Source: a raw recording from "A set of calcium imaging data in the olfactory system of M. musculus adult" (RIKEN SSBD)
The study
In vivo two-photon GCaMP imaging of sensory neuron cell bodies, their axon terminals in olfactory bulb glomeruli, and mitral/tufted cells, comparing activity during nasal airflow and during odors at several dilutions.

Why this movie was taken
It is one recording of many in the odor series. A living, tracheotomized adult mouse gets artificial sniffing (one cycle per 0.6 s, inferred) and ethyl hexanoate 1:100 (from the file name). GCaMP3 is in mitral/tufted cells, inferred to be dendrites in glomeruli; mouse line not stated. Both panels show the same 509 x 509 µm field (1.99 µm per pixel). Left: fluorescence, fixed contrast. Right: dF/F against the 48-53 s mean; black no change, red to yellow to white increase, blue to cyan decrease. 88 frames, 0.429 s apart, 39.9-77.3 s of an 81 s recording. Odor onset, about 55 s, is inferred from signal timing in sampled trials, so latency cannot be tested independently; odor end is not given. Frames are 3-frame running means, dF/F is blurred, and motion and bleaching are uncorrected. Sniffs are not resolved; fast flicker or banding may be aliasing.

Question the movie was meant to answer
Does fluorescence change around the inferred odor time, and if so where, in which direction and for how long?

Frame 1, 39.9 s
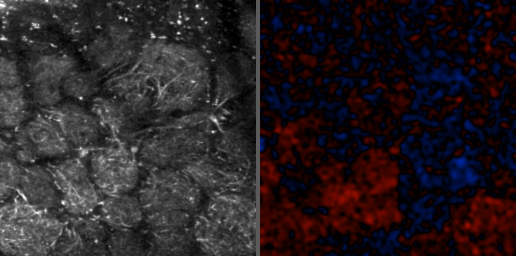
Mitral and tufted cells, the output neurons of the olfactory bulb, each send an apical dendrite into a glomerulus, where it branches into a tuft. The rounded territories here, roughly 80 to 140 µm across, are probably glomeruli filled with these GCaMP3-labelled tufts, and the bright fibres sweeping into and between them are probably dendritic trunks. In the mouse, sensory axons carrying the same odorant receptor converge on the same glomerulus and release glutamate there; the tufts depolarize, calcium enters and GCaMP3 brightens. Periglomerular and short-axon cells inhibit the tufts, so an odor can lower calcium as well as raise it. Airflow alone can also drive some sensory neurons. The experiment asks which glomeruli change their output when ethyl hexanoate, a fruity ester, joins that airflow.

The network is now about 15 s before the inferred odor, under artificial sniffing alone. Calcium signal is already uneven: several neighbouring glomeruli sit slightly above their 48-53 s level, while others sit slightly below it. One elevated patch ends sharply, close to a glomerular border, as expected if each glomerulus has its own ongoing drive. Uniform bleaching could not produce both signs, but a slight focus shift could. One frame cannot separate sniff-driven activity from slow drift.

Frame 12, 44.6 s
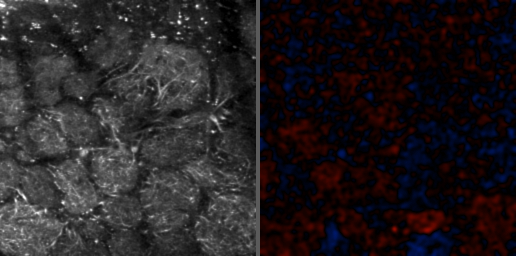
Before any odor, mitral and tufted cell output fluctuates under airflow alone, and some glomeruli do so together while others stay quiet. The broad elevation seen earlier is largely gone within about a second, too fast for slow drift. One round glomerulus that had been part of it then brightens as a unit, peaking near 42.9 s with a sharp outline, and fades over the next second. The lower left corner glomerulus rises in the same frames, and had risen at 41.6 s too. A smaller territory nearby is up by 43.8 s and is still weakly raised now, while another glomerulus dips around 42.0-42.9 s.

The sharp outlines and unmoving dendrites favour calcium in tufts over a focus shift. Shared timing in separate glomeruli points to a common drive, most simply airflow-driven sensory input, though aliasing of the sniff cycle would distort its apparent pace. Artificial sniffing or steady airflow is reported to drive sensory axons in about half of glomeruli (PMC13116878). The isolated rise of the small territory could instead come from external tufted cells, which burst spontaneously in slices. An odor response must exceed these brief, modest fluctuations.

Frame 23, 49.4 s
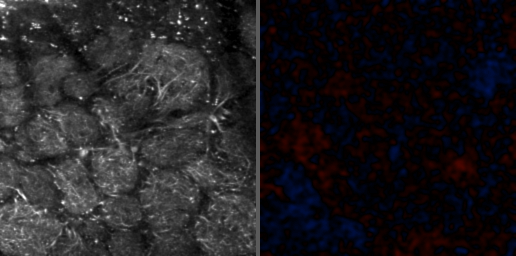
The mitral and tufted network keeps fluctuating under airflow alone, with no lasting change in any glomerulus, and several lower glomeruli now fluctuate together. At 45.9 s the round glomerulus, its fibre-streaked neighbour and both lower corner glomeruli rise as a group, and they dip and rise again about every 1.5 s. A 0.6 s sniff sampled every 0.43 s would appear at just that pace, so this is most simply sniff-locked activity seen aliased; frame averaging shrinks it to a few percent, so the real modulation is probably larger. The elongated, upper and fibre-rich glomeruli show little of this rhythm, which argues against whole-tissue motion and suggests that airflow drives some receptors' glomeruli more than others.

Other changes are more local. The small raised territory noted last time is back near baseline by 45.5 s. A glomerulus next to the lower left corner is raised at 46.3-46.8 s, low at 48.5 s and raised again at 49.4 s, and the large fibre-rich glomerulus dips at 47.6 s and recovers within a second.

Because the rhythm is aliased, these reversals cannot be read as true calcium kinetics. The map also quietens after 48 s partly because those frames define the baseline, so this need not mean the cells calmed.

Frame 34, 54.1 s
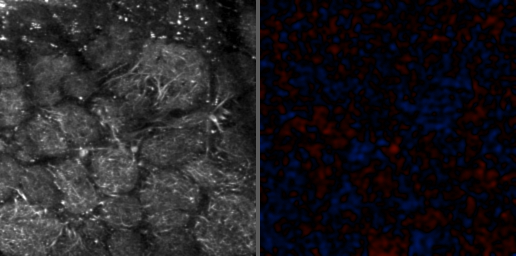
The mitral and tufted network still shows only brief, local fluctuations under airflow alone, and no glomerulus has begun a sustained response by 54.1 s. The corner glomerulus swings from low at 49.4 s to raised at 51.9 s and low again at 53.2 s. Part of an elongated glomerulus nearby dips at 51.9-52.4 s, then is slightly raised at 53.2 s. Such a quick reversal argues against lasting inhibition; uneven sniff-driven input or aliasing of the sniff cycle is more likely. The faint dip beside the large fibre-rich glomerulus at 54.1 s is banded, so it is weak evidence for inhibition.

A soma-sized bright spot at a glomerular edge, perhaps an external tufted cell, is slightly low at 49.4-50.2 s and raised at 53.2-54.1 s. It may be firing without its whole glomerulus, though slight movement of so bright a structure could mimic this.

Fluctuations stay small just after the baseline window too, so the quiet is not only a reference effect.

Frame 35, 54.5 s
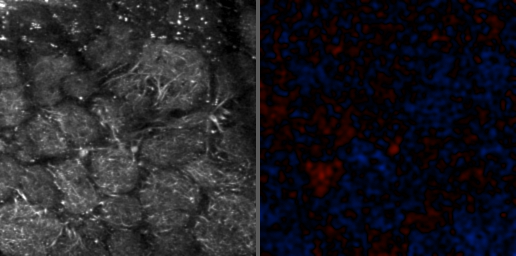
Mitral and tufted cell dendrites in one part of the network have raised their calcium just before the inferred odor onset, but the rise is too new and too small to call a response. At 54.5 s a compact patch appears over the upper part of the elongated, fibre-streaked glomerulus in the lower left, which was only weakly and patchily raised at 54.1 s. Its confinement to that territory suggests tufts sharing extra input. This could be another spontaneous or sniff-driven fluctuation, or the first edge of odor drive, because frame averaging may bring slightly later signal into this frame. Whether it grows and lasts will decide.

The soma-sized spot stays raised, so persistent firing is possible, though slight movement is not excluded. The dip beside the large fibre-rich glomerulus has faded, and the corner glomerulus is faintly low again, which fits the background fluctuations rather than odor-evoked inhibition.

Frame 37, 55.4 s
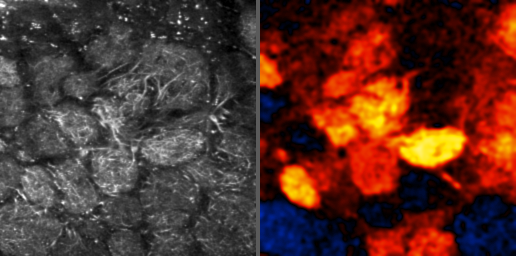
The mitral and tufted network has begun a strong response to the inferred odor, with calcium rising in many glomeruli and falling in a few. At 54.9 s several tufts rise together, led by a small oval glomerulus at lower left. By 55.4 s the elongated glomerulus right of centre overtakes it, and more glomeruli join. Two other trials of this field begin within one frame of the same time, so a timed stimulus, not a spontaneous event, drives it. Brightening in raw fluorescence and sharp borders point to strong receptor-specific input, probably glutamate from sensory axons tuned to the ester; 1:100 may be strong enough to recruit weaker receptors too. Frame averaging blurs their exact order.

Most of the large fibre-rich glomerulus stays near baseline, while thin processes at its margin rise, probably dendrites of active neighbours.

Both lower corner glomeruli fall as units. Lateral inhibition through periglomerular or short-axon cells is one explanation. Loss of sensory drive is at least as likely: these glomeruli carried the airflow rhythm, and imaging of glutamate and calcium together found mitral and tufted suppression nearly always matched by reduced glutamate (PMC8059884).

The glomerulus patchily raised at 54.5 s does join the response, but more weakly than the oval beside it, so that patch was probably background rather than the main response's first edge.

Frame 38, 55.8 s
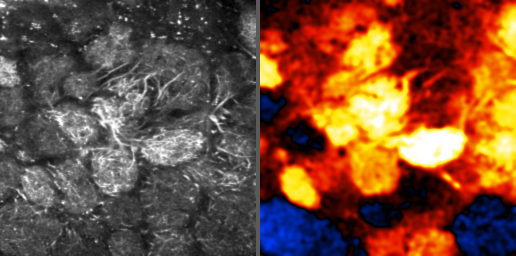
The tufts already recruited by the odor are still gaining calcium, so sensory input is probably still building or GCaMP3 is still catching up with it. The elongated glomerulus reaches the top of the display scale, so its further rise is hidden; the central cluster nearly joins it, and glomeruli along the right edge strengthen sharply. The small oval early leader still rises, to about 90% above baseline, but gains only a third to a half as much as the elongated glomerulus and central cluster and is overtaken, so glomeruli differ in time course, perhaps through receptor affinity or local inhibition.

Thin processes also brighten, including one beyond the elongated glomerulus and a straight one crossing the still weak fibre-rich glomerulus. They are probably dendrites of cells whose tufts lie elsewhere. In slices, mitral cell spikes travel along the apical dendrite, so these cells may be firing.

The lower left corner glomerulus falls further and the right one stays low while neighbours rise, favouring odor-linked suppression over background flicker. The weak dip just below the elongated glomerulus largely fades.

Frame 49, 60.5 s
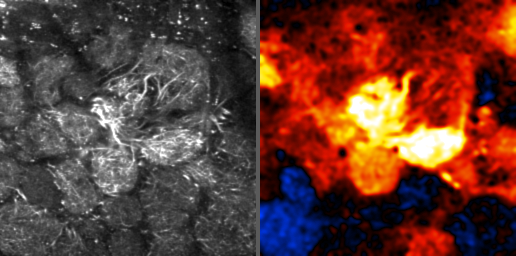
The odor response peaks and then splits into glomerulus-specific time courses: some mitral and tufted tufts stay active while others shut off. Most recruited glomeruli are brightest around 56.7 s. The small oval early leader has already lost half its rise by then, is at baseline by 57.5 s and below it from 58.0 s. The upper glomerulus fades after 57.5 s, and parts of the right-edge group fall from 57.5 s to baseline or slightly below it by 60.5 s. The elongated glomerulus and central cluster remain high, easing more slowly.

Simple odor removal cannot easily explain losses while neighbours persist. Inhibition, or sensory axons adapting or entering depolarization block at this strong dose, probably silences the early decliners; bleaching should not be so selective. In mice, glutamate input to some glomeruli adapts more as odor concentration rises (PMC8059884), which favours a sensory contribution.

A left-of-centre glomerulus, low at 55.8 s, is raised by 57.5 s, and the large fibre-rich one rises weakly to a plateau by about 57 s, suggesting slower input or released inhibition. The straight process above the elongated glomerulus dims from its peak along with both that glomerulus and the central cluster, so it cannot be assigned to either. The lower left corner stays suppressed, the right one returns to about baseline, and the glomerulus below the elongated one falls again from about 58 s.

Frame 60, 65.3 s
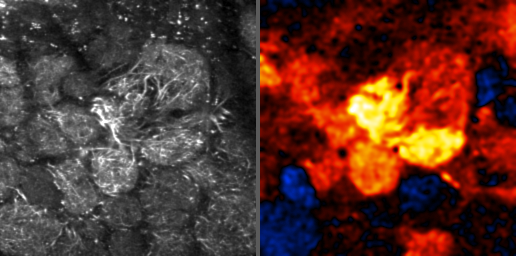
The odor response is winding down slowly and unevenly: the strongest mitral and tufted tufts lose calcium while weaker ones hold. The elongated glomerulus drops off the top of the display scale and fades steadily to 65.3 s; the central cluster eases less. GCaMP3 usually decays within about a second once calcium falls, so this multi-second decline suggests persisting but weakening drive, probably from receptor adaptation or growing inhibition. Lingering odor after valve closure would look similar.

The round glomerulus below the cluster declines only slightly, with a clear ripple near 1.5 s, the pace of an aliased sniff, so its drive probably still follows each sniff. The large fibre-rich glomerulus holds its modest plateau, about 20% above baseline, without gaining. Uniform bleaching or a general loss of odor should have pulled both down with the others. The upper glomerulus returns to near baseline.

The former oval leader and the glomerulus below the elongated one stay low, while the lower left corner is still suppressed but has recovered about half its deficit. Suppression therefore outlasts the peak of excitation and weakens in one place as excitation weakens. Sustained lateral inhibition or continued loss of sensory drive could both do this.

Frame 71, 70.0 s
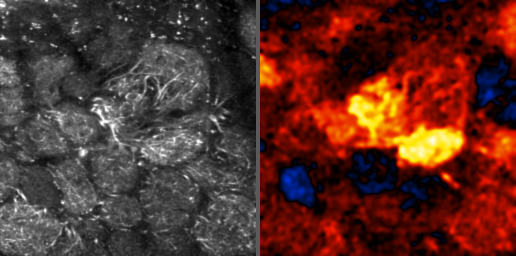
The mitral and tufted network changes state abruptly between about 66 and 68 s, probably because odor delivery ends. The round glomerulus below the central cluster holds its calcium until about 67.0 s, has lost half of it by 67.5 s and is below baseline by 68.3 s, so its excitatory drive probably stopped. The active glomerulus near the lower edge shuts off between 66.1 and 67.8 s. At the same moment the lower left corner swings from suppressed to about 14% above baseline by 68.3 s, and the right corner and the small glomerulus between them also rise above baseline. Such overshoot suggests release from inhibition, or airflow drive returning once the odor leaves; rebound firing could add to it.

Opposite changes in separate glomeruli argue against a focus shift, and two other trials switch at the same time, which ties the event to the stimulus.

A soma-sized spot just outside the round glomerulus brightens above its pre-odor level from 67.4 s, as that tuft shuts off. A minority of juxtaglomerular cells respond to odor offset (PMC3578271), and this may be one.

The elongated glomerulus rebrightens from 67.4 s to a peak near 69.5 s, and the left-of-centre glomerulus also rises briefly, so inhibition or overdriven sensory axons may have been limiting them. The central cluster keeps easing. The former oval leader stays low, so its suppression outlasts the corner's.

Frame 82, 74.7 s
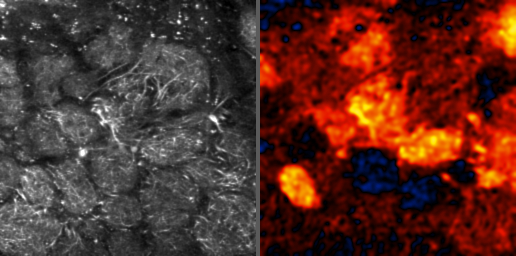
The small oval glomerulus that led the response and then went silent switches back on, so its tufts regain strong excitatory drive seconds after odor delivery probably ended. Its calcium deficit shrinks by 70.9 s, turns into a gain by 71.7 s and plateaus around 73.4-74.7 s, while raw fluorescence refills the whole territory. Two other trials reactivate it at the same time, so this is a reproducible consequence of the odor. Being active first and again late fits sensitive receptors: their axons may have entered depolarization block at the full dose and recovered as lingering odor thinned. In mouse sensory neurons, depolarization-induced sodium channel inactivation is thought to limit spiking at high doses (PMC6045664). Inhibition is a real alternative: in other mice, the most sensitive mitral and tufted glomeruli lose output at high concentration, and inhibition between glomeruli can model this (PMC11908152).

The upper glomerulus, another early decliner, follows more slowly and stands out by 73.9-74.7 s, and the right-edge group rises too. Meanwhile the elongated glomerulus and central cluster fade gradually, the overshoot in the lower corners subsides, the left-of-centre glomerulus returns to baseline by 71.7 s, and the fibre-rich one moves toward baseline.

The round glomerulus and the one below the elongated one stay slightly below baseline, so inhibition or reduced sensory drive persists locally. A soma-like spot beside the fibre-rich glomerulus brightens, perhaps an external tufted cell.

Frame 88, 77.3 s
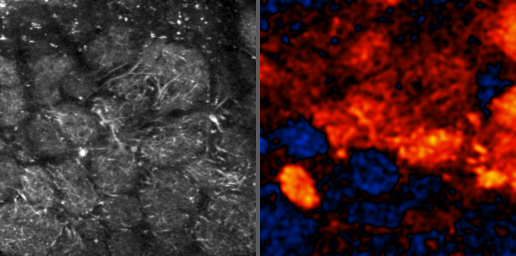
The late odor activity is fading unevenly while the reactivated oval glomerulus keeps much of its output. Its mitral and tufted tufts hold a plateau to about 75.2 s, then ease by roughly a fifth to 77.3 s, still strongly raised over 5 s after turning positive. So long an activation fits renewed sensory drive from lingering odor better than brief rebound from inhibition; slow release from sustained inhibition would also fit. The central cluster and elongated glomerulus fade further, so their drive is probably weakening.

A glomerulus just above the oval one sinks below baseline as a unit, patchily from 75.6 s and fully by 76.9 s. Its gradual, sharply bordered loss suggests local inhibition or reduced sensory drive. The round glomerulus is near baseline at 76.0 s and slightly below it again by 77.3 s.

In the last half second or so the upper glomerulus, central cluster and both lower corners drop together while the fibre-rich glomerulus rises slightly. Two other trials of this field show the same changes at the same time, so a timed change in odor or airflow is more likely than a chance focus shift; the movie does not say which.

Excitation and suppression both still persist about 22 s after inferred onset, so the network has not returned to its pre-odor state.

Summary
Mitral and tufted cells collect sensory axon input in glomerular tufts, where local interneurons can inhibit them; GCaMP3 reports the resulting calcium. From 39.9 to 54.5 s, under airflow alone, glomeruli showed only small fluctuations. Several lower glomeruli fluctuated together about every 1.5 s, as aliased sniffing predicts, so they probably follow airflow. From 54.9 s many tufts gained calcium, most peaking near 56.7 s, while both lower corner glomeruli fell. The responses then diverged. The small oval leader was below baseline by 58.0 s, whereas the central cluster and elongated glomerulus stayed active. Between about 66 and 68 s the round glomerulus switched off, the lower corners overshot baseline and the elongated glomerulus rebrightened, probably because odor delivery ended. The oval glomerulus turned positive again by 71.7 s and was still high at 77.3 s. Two other trials of the same odor and field repeat this sequence closely. Receptor-specific drive, depolarization block or adaptation, inhibition and lingering odor could together produce it, but the movie shows only calcium, not these mechanisms.

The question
Yes: mitral and tufted tufts change their calcium strongly around the inferred odor time. Frames at 54.9-56.7 s show increases across the central, right-edge and several other glomeruli, far above the 54.1 s background, with decreases in the lower corners. Duration differs by glomerulus: the oval's first rise lasts about 2.5 s, the round one's about 12.5 s (half lost by 67.5 s), and the elongated glomerulus and central cluster remain raised at 77.3 s. The lower left corner is low until 66.6 s, about 14% above baseline at 68.3-70.0 s, and slightly low in the last frame. Place and direction are clear; duration is partly answered because recording stops before recovery and odor end is unknown. Agreement with the two other trials to within about one frame at onset ties the response to a timed stimulus. Onset was still inferred from signal, so latency cannot be measured, and odor cannot be separated from a change in airflow without an air-only control.

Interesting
First, the oval glomerulus responds, falls silent, then reactivates (55.8, 65.3, 77.3 s), in all three trials viewed. Sensitive sensory axons may enter depolarization block at high dose and recover as odor thins. Inhibition recruited at high dose is a serious alternative, since sensitive mitral and tufted glomeruli lose output at high concentration and inhibition can model this (PMC11908152). The sequence is clear, its cause open. Imaging axon terminals and tufts across dilutions, with measured odor clearance, would test it.

Second, several lower glomeruli that follow the airflow rhythm change in the opposite direction to the main response: the lower left corner is suppressed during odor, and it, the right corner and the small glomerulus between them rise above baseline at about 67-70 s, just as the round glomerulus drops from excitation to slightly below baseline. Release from inhibition, or return of airflow drive blocked by the odor, could explain the overshoot. The change is clear and repeatable, its cause uncertain. Recorded valve and airflow timing, faster imaging that resolves sniffs, local GABA receptor block and axon imaging would separate these.

Third, a soma-sized spot just outside the round glomerulus brightens from 67.4 s, as that tuft shuts off, and is about a third brighter than before odor at 77.3 s. The two other trials show the same step, so chance focus shift is unlikely. It may be a juxtaglomerular cell responding to odor offset, as a minority do (PMC3578271), perhaps an external tufted cell. The timing is fairly secure, the identity is not. Targeted recording and dye filling would test it.

